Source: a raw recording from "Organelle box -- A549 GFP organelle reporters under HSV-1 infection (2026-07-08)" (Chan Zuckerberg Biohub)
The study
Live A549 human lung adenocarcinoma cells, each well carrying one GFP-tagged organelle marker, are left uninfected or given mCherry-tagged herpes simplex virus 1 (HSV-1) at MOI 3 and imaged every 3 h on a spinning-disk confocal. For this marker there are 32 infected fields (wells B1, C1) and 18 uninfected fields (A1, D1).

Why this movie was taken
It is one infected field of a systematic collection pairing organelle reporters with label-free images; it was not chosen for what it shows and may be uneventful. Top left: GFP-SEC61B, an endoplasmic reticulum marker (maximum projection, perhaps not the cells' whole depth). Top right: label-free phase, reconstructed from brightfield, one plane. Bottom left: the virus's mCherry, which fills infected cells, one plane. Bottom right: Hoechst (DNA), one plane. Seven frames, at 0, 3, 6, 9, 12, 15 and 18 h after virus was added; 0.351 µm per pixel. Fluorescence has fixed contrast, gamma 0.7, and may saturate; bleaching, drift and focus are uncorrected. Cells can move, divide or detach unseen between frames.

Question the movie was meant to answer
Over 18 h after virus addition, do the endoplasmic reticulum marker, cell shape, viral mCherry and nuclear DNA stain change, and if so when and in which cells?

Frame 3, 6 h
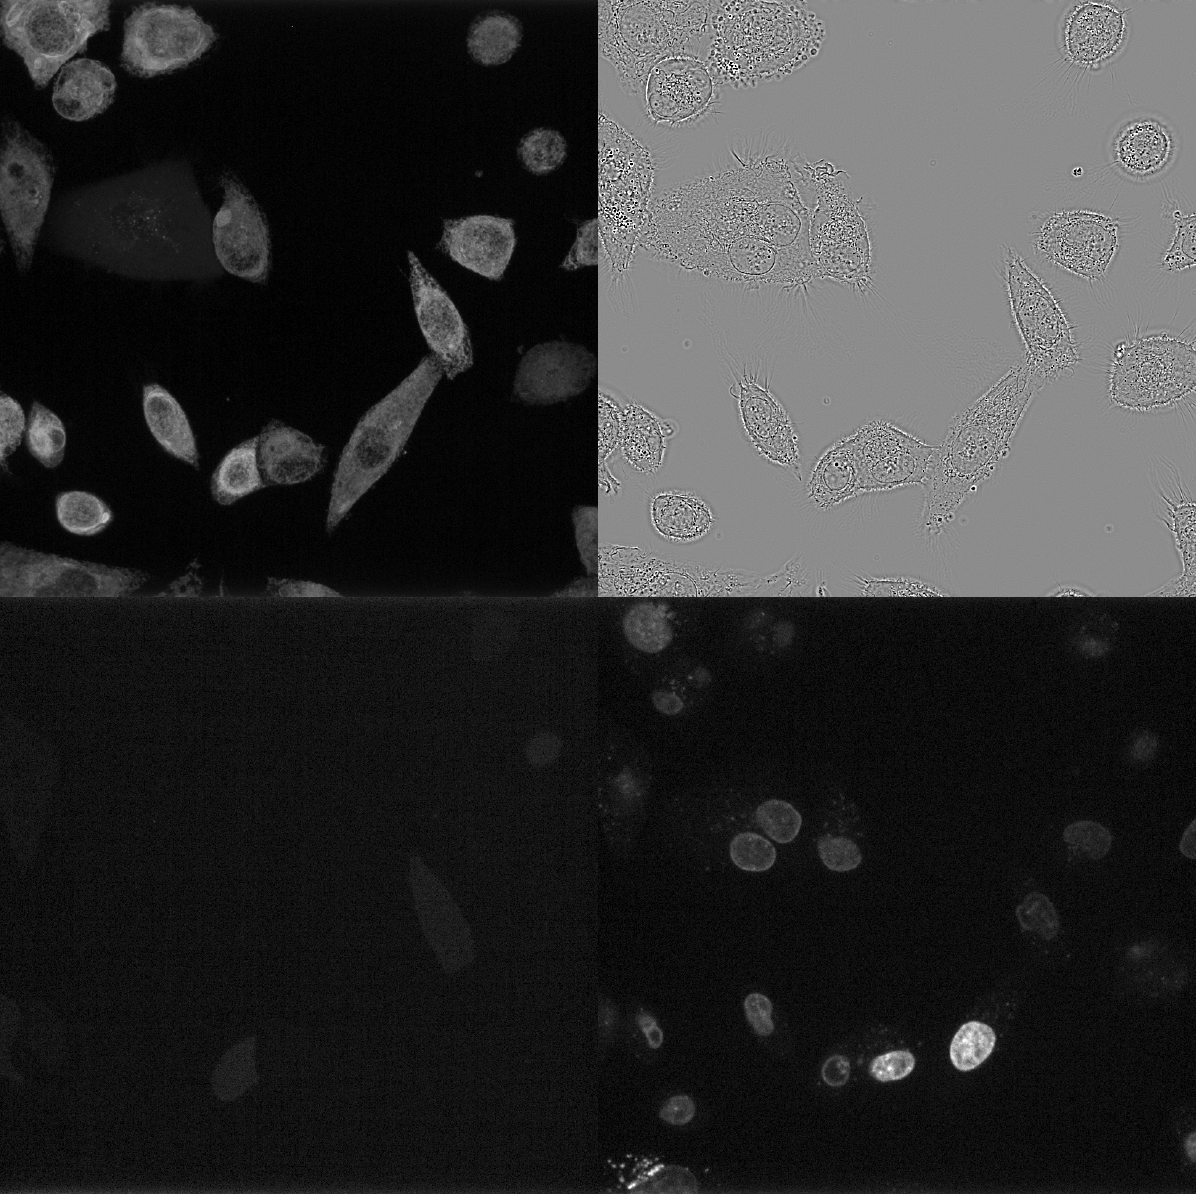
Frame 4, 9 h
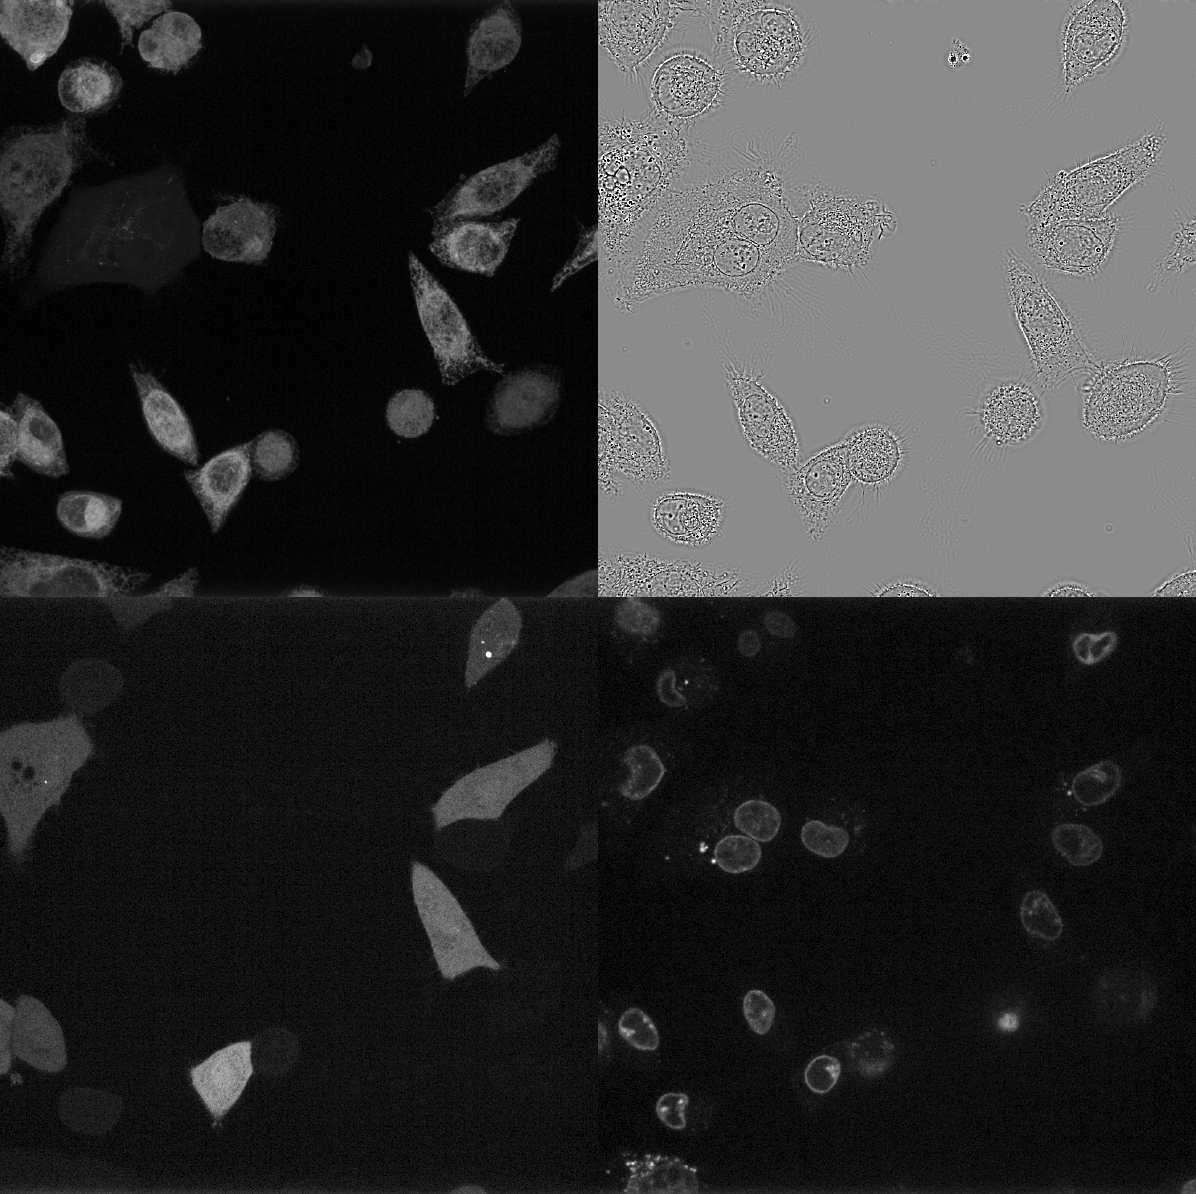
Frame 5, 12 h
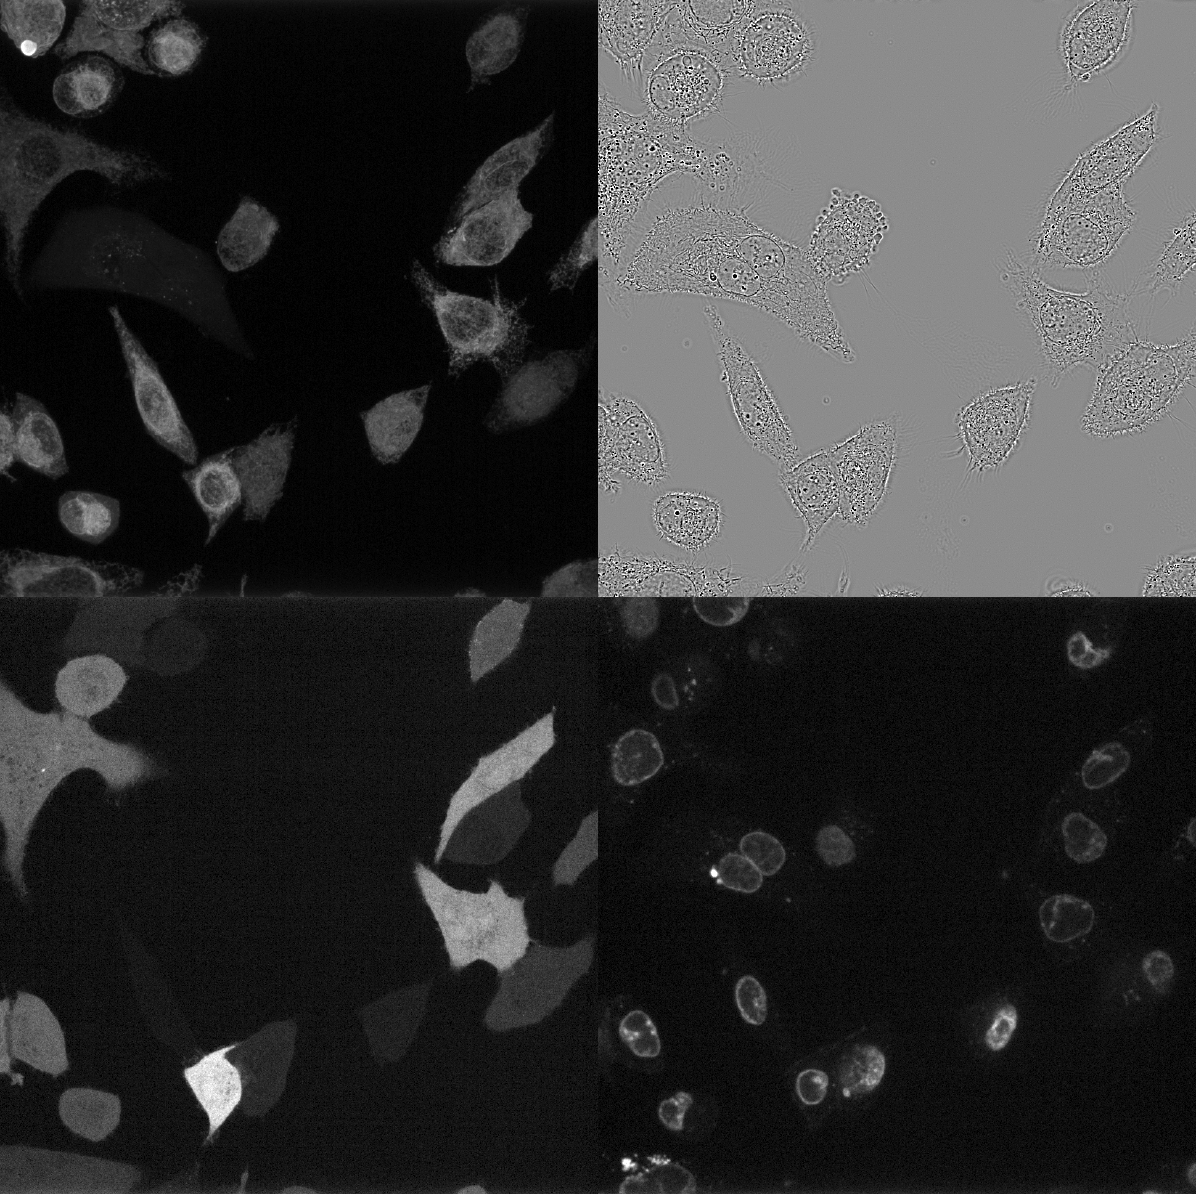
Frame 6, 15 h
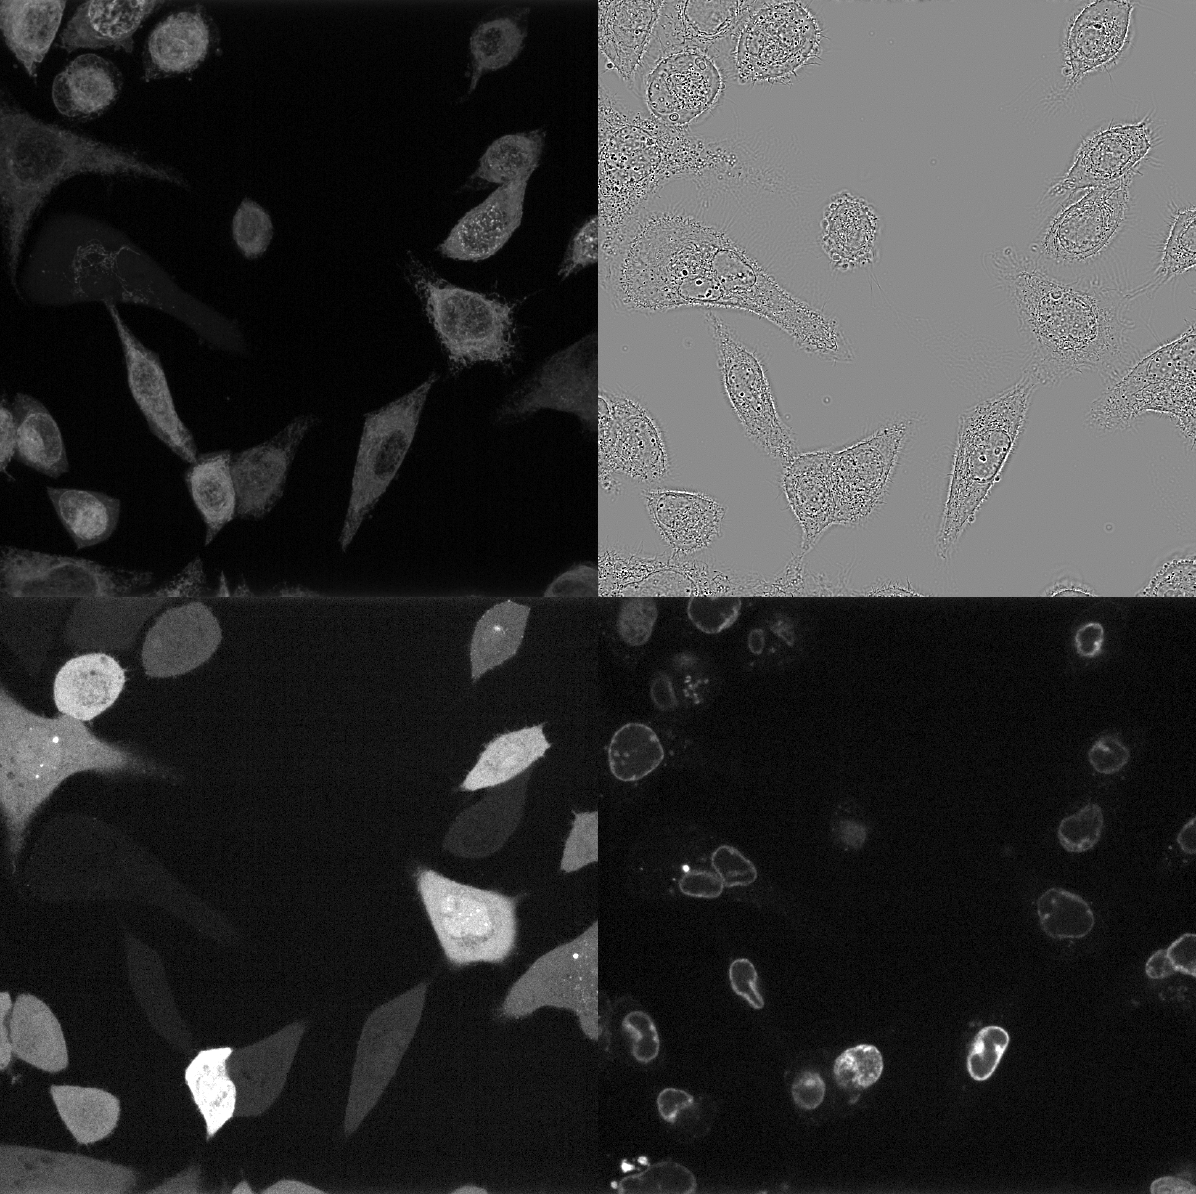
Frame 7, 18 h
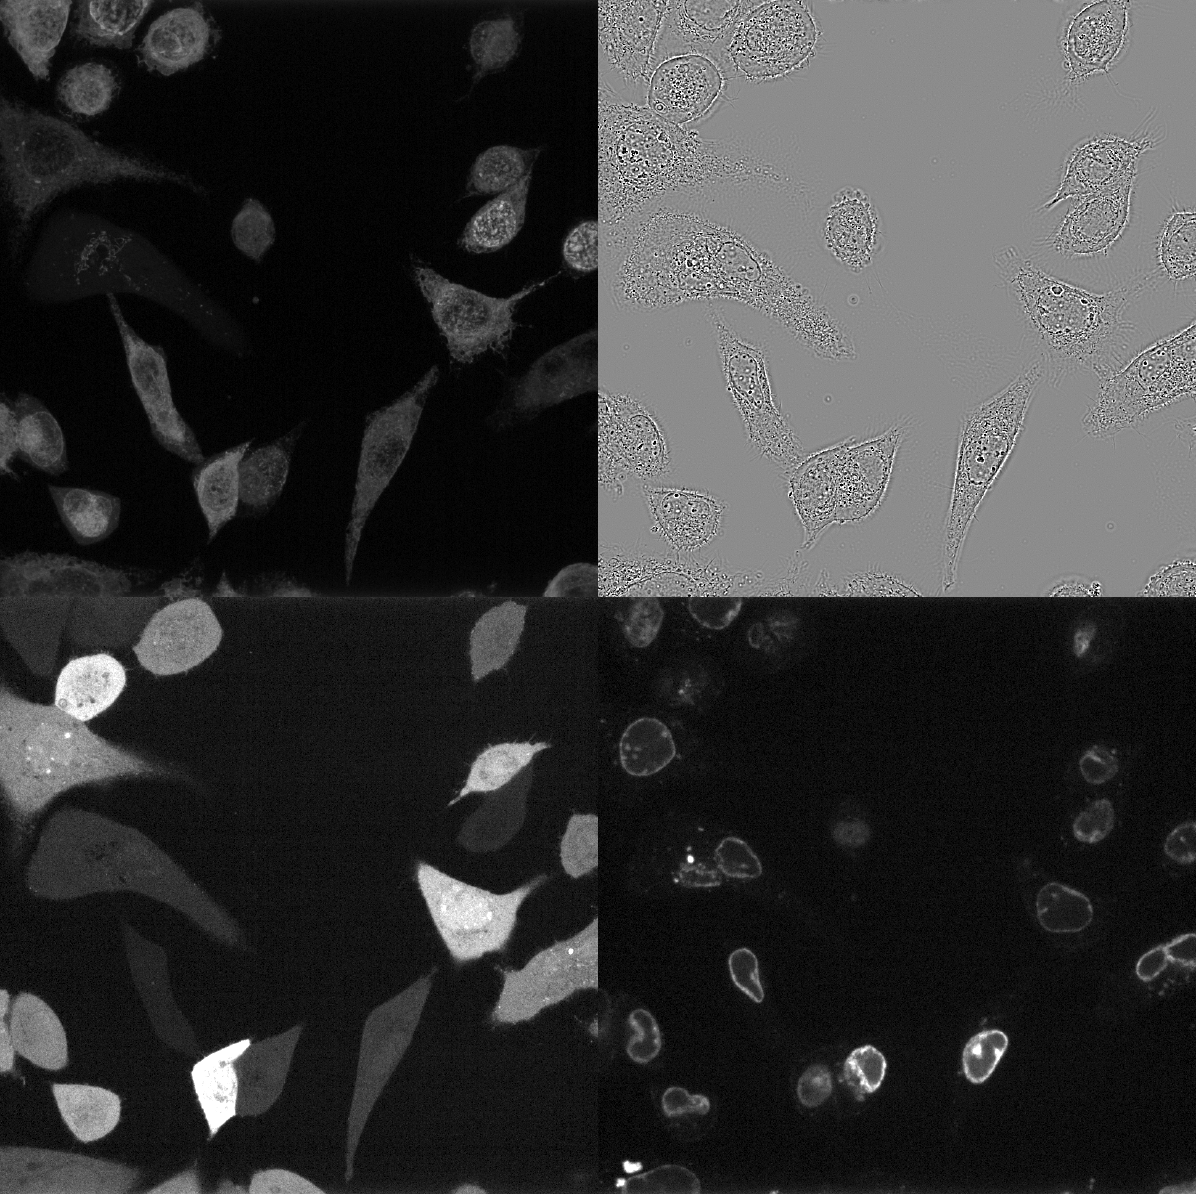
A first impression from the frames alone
The ER reporter forms a coarse honeycomb across infected nuclei in cells with modest viral reporter. Seen: GFP-SEC61B spots or meshes appear inside the Hoechst rim, in one top-left cell from 12 h and in three cells at 15 h. The pattern lasts to 18 h and becomes bolder in the right-edge cell. Three uninfected fields lack it and two other infected fields show it. The upper-right cell does this while its mCherry stays low, whereas the saturated small cell shows no such mesh in the notes. Known: HSV-1 remodels the nuclear envelope during capsid egress. Inference: ER or nuclear-envelope membrane may invaginate into the nucleus or stack against it, perhaps letting an ER tail-anchored protein reach inner nuclear membrane. Low reporter in the same cells could mark an egress-heavy or translation-limited course. Because this is a maximum projection, ER lying above or below the nucleus is a real alternative.

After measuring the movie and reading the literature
ER marker speckles over nuclei late in herpes infection
At 18 h of herpes simplex infection, a fluorescent endoplasmic reticulum marker formed bright spots over 20 of 114 measured nuclei in four infected fields and none of 87 in two uninfected fields; whether the spots lie inside the nucleus is untested.

The decisive test, whether the spots lie inside the nuclear volume, cannot be run: GFP is a maximum projection. The projection could stack ER from above or below the nucleus onto its outline. It cannot by itself explain why infected and uninfected fields, processed alike, differ.

What is seen is a late change in the ER marker. In the upper-right cell of this field the ER is diffuse with a smooth nuclear rim at 12 h; at 15 h its nuclear footprint fills with bright puncta that persist to 18 h (0, 18, 13 spots). The right-edge and top-left cells do likewise by eye, the latter with thick strands.

It is not confined to this field. At 18 h, 20 of 114 measured nuclei in four infected fields are positive, in every field, against 0 of 87 in two uninfected fields; infected fields at 0-6 h give 0 of 376. Only two uninfected fields, one per well, were opened, and infected fields of a well may overlap. Some positives are weak: at 15-18 h, 5 of 29 have no clear enrichment over the surrounding ring and 10 of 29 are no brighter than it. Clear cases are fewer than the count.

The reader's link to modest viral reporter came out against. At 18 h 10 of 19 nuclei in the highest mCherry bin are positive and 0 of 23 in the lowest. The upper-right cell is an exception, and the brightest small cell lacks spots, so reporter level does not decide alone.

The cause is untested. SEC61B is a tail-anchored ER membrane protein and the ER is continuous with the nuclear envelope, through which HSV-1 capsids bud (established knowledge). I infer virus-remodelled nuclear-envelope or intranuclear membrane (about 60%), with ER clumped on the outer nuclear surface the main rival (about 23%). Spots have no counterpart in single-plane phase or mCherry, and if anything slightly more Hoechst; their density is even from centre to edge. None of this supports an intranuclear position, and alignment of the panels was not established.

The nearest paper opened, PMC6107581, reports puncta and inner-membrane invaginations in HSV-1 infection after ESCRT-III depletion; related folds or herniations follow US3 deletion or DDX3X loss, while soft X-ray imaging found no dramatic envelope change. What is left as new is the live SEC61B pattern, its timing and its frequency. I found no print report in open papers, and the record has no paper. The archive's GFP stacks would settle the location.

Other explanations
1. ER fragments or aggregates on the outer nuclear surface, above or below the nucleus (about 23%). For: the projection removes depth; no single-plane counterpart; 5 of 29 positives have as many or nearly as many spots in the ring. Against: 24 of 29 are enriched at least twofold over the nucleus.

2. GFP-SEC61B, or GFP cut from it, condensing in the nucleus without membrane (about 10%). For: dispersed spots across the footprint. Against: a tail-anchored protein should stay on membrane (established knowledge); thick strands reach the rim in the top-left cell. Untested.

3. Generic dying or rounding-cell change (about 6%). For: the right-edge cell rounds by 18 h. Against: the upper-right cell was spread when spots appeared; 0/166 in uninfected fields at 15-18 h. Rounded uninfected cells were few and not scored separately, so this is weakly tested.

4. Noise, bleed-through, focus or saturation (about 1%). Same detector: 0/376 early, 2/532 uninfected. Averages show no mCherry counterpart. Saturation affects at least one nucleus (C1_2 y463 x95, 99th percentile 255).

Low mCherry as a sign of an egress-heavy or translation-limited course: came out against, in four infected fields.

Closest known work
Nearest, PMC6107581 (passages read). Same: puncta at the rim and in the nucleus of HSV-1-infected cells, with EM inner-membrane invaginations; it says similar structures occur with US3 mutants and knockdowns of de-envelopment factors. Differs: host ESCRT-III depleted, fixed cells, UL34 and lamin A/C rather than an ER marker; in undepleted cells CHMP4B puncta lay with lamin, not with ER calnexin.

PMC6681629 (passages read): US3-deleted HSV-1 makes nuclear-membrane folds and invaginations; gK found in nuclei with or without US3. Differs: mutant, fixed cells.
PMC9892522 (passages read): wild-type HSV-1 with DDX3X depletion gives virion-filled nuclear herniations. Differs: depletion, EM.
PMC12548478 (passages read): KSHV increases nucleoplasmic reticulum; cites HSV-1 lamin-positive intranuclear protrusions. Differs: other virus, days.
PMC9262197 (passages read): soft X-ray finds no dramatic nuclear-envelope change with HSV-1. A contrast.
PMC7948757 (passages read; my ER terms returned no ER marker result), PMC6080407 (ER, nuclear envelope and Golgi continuity by EM), PMC6406291 (VAPB in egress), PMC13757682 (review, no match to invagination found): passages read only. PMC4664973: abstract only, HCMV inner-membrane infoldings.

Left as new: SEC61B spots or mesh over nuclei in live infected cells, with timing and frequency by viral reporter.

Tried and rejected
A high-pass coefficient of variation failed: control nuclei and single bright bars scored high. A 35% threshold scored control nuclei. The 50%, 8-spot rule was chosen after seeing those results, so its specificity is not from an independent test; it holds at 6, 10 and 12 spots (15-18 h: 49, 20, 17 of 224 infected, 0 of 166 uninfected). Spot-aligned averages and radial density did not resolve depth. My check of panel alignment was inconclusive (best offsets disagreed between the two controls and one sat at the search limit), so a small channel offset could have weakened those averages. Cells were not tracked; 15-18 h counts repeat nuclei, so 18 h alone is used for the main claim. Low mCherry as a marker was tested and rejected.

